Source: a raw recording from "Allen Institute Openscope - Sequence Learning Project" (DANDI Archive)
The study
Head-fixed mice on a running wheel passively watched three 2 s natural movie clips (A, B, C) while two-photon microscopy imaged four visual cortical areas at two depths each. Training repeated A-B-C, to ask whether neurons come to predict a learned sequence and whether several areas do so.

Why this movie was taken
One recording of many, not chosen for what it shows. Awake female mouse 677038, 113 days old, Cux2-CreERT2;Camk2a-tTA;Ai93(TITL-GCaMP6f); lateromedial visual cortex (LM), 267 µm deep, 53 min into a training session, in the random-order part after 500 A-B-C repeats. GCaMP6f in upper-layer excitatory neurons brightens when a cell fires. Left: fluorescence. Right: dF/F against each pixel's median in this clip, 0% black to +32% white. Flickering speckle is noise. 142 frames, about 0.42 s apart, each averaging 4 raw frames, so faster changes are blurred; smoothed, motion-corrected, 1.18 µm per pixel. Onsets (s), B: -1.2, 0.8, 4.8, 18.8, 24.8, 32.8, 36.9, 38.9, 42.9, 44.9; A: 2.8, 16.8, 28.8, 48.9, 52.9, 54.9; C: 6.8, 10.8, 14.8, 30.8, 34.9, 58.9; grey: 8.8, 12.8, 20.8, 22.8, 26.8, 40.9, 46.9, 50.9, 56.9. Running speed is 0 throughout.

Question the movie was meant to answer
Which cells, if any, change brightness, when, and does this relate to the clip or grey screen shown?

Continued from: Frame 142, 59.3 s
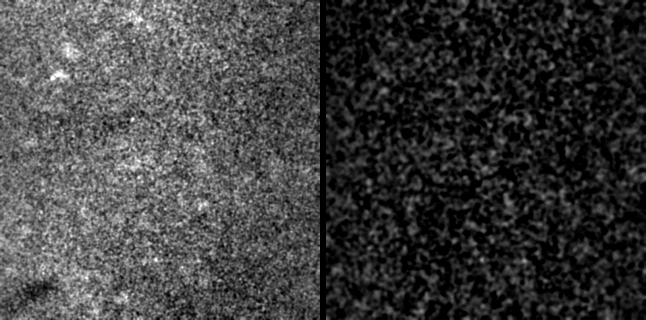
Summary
LM upper-layer excitatory neurons fire sparsely here. When one spikes, calcium enters and GCaMP6f brightens; when spiking stops, calcium is cleared and the soma usually fades within about a second. Over this minute, single cells or small groups flare while most stay silent. One soma is bright at 0.0 s, in B. The neuron near the bright pair is active at 6.7 s and 10.5–11.3 s, and again at 24.0–25.2 s, when it, the mid-field cell and at least two other somata fire close together, starting in grey. One cell fires at 8.4 s (C) and again at 30.3 s (A). A central neuron fires in each of the last five Bs (33.6, 37.8, 39.5, 43.7 and 45.4–45.8 s), with the strongest of these bursts at 39.5 s. Later, an edge cell fires in grey at 51.7 s and another in two successive As (53.4–53.8 and 55.5–56.3 s). By 59.3 s no soma clearly responds. The bright pair stays bright throughout, mostly from high baseline.

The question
The movie answers this partly. Individual cells change brightness at clear times, and one has a probable relation to a clip. The central neuron rises 0.5–0.9 s into B in five successive showings and is never as bright in A, C or grey. Shuffling the stimulus labels over the whole field gives so strong a clip preference in about 2% of cases (about 6% if the whole clip is averaged). It gave no clear rise in the earlier Bs, however. Weaker candidates, picked after the fact, are a far-side cell in the first three Cs, a cell 0.3 s into two of the Cs, the mid-field cell's neighbour in two later Cs, an edge spot late in three Bs and an edge cell in the last two As. Other active cells, such as the near-pair and mid-field ones, fire across clips or in grey. No visible group marks trained or broken transitions. Few repeats, noise and missed spikes mean weak tuning or prediction cannot be excluded.

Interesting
1. The central neuron responds in none of the earlier Bs clearly, then in five in a row. The repeat is fairly secure; the reason is not. Brain state may gate the drive, the response may be strengthening, or chance may suffice. Track this registered cell over all Bs of the session and test whether pupil or population state predicts its response.

2. At least four neurons fire close together in grey from about 23.5 to 25.2 s, without running. This could be a spontaneous assembly or an arousal change. I am confident of the co-activity, unsure of the cause. Compare co-firing with shuffled data over the session, alongside pupil size.

3. The whole field brightens and dims in a pattern fixed by each clip and stays steady in grey. It changes almost equally inside the dark vessel and in tissue, and a V1 movie of the same mouse shows nearly the same pattern for each clip. Screen light reaching the detector is therefore much likelier than focus or neuropil. It raises or lowers displayed dF/F everywhere, so weak clip responses should be judged against nearby background. Showing the clips with the laser off would settle it.

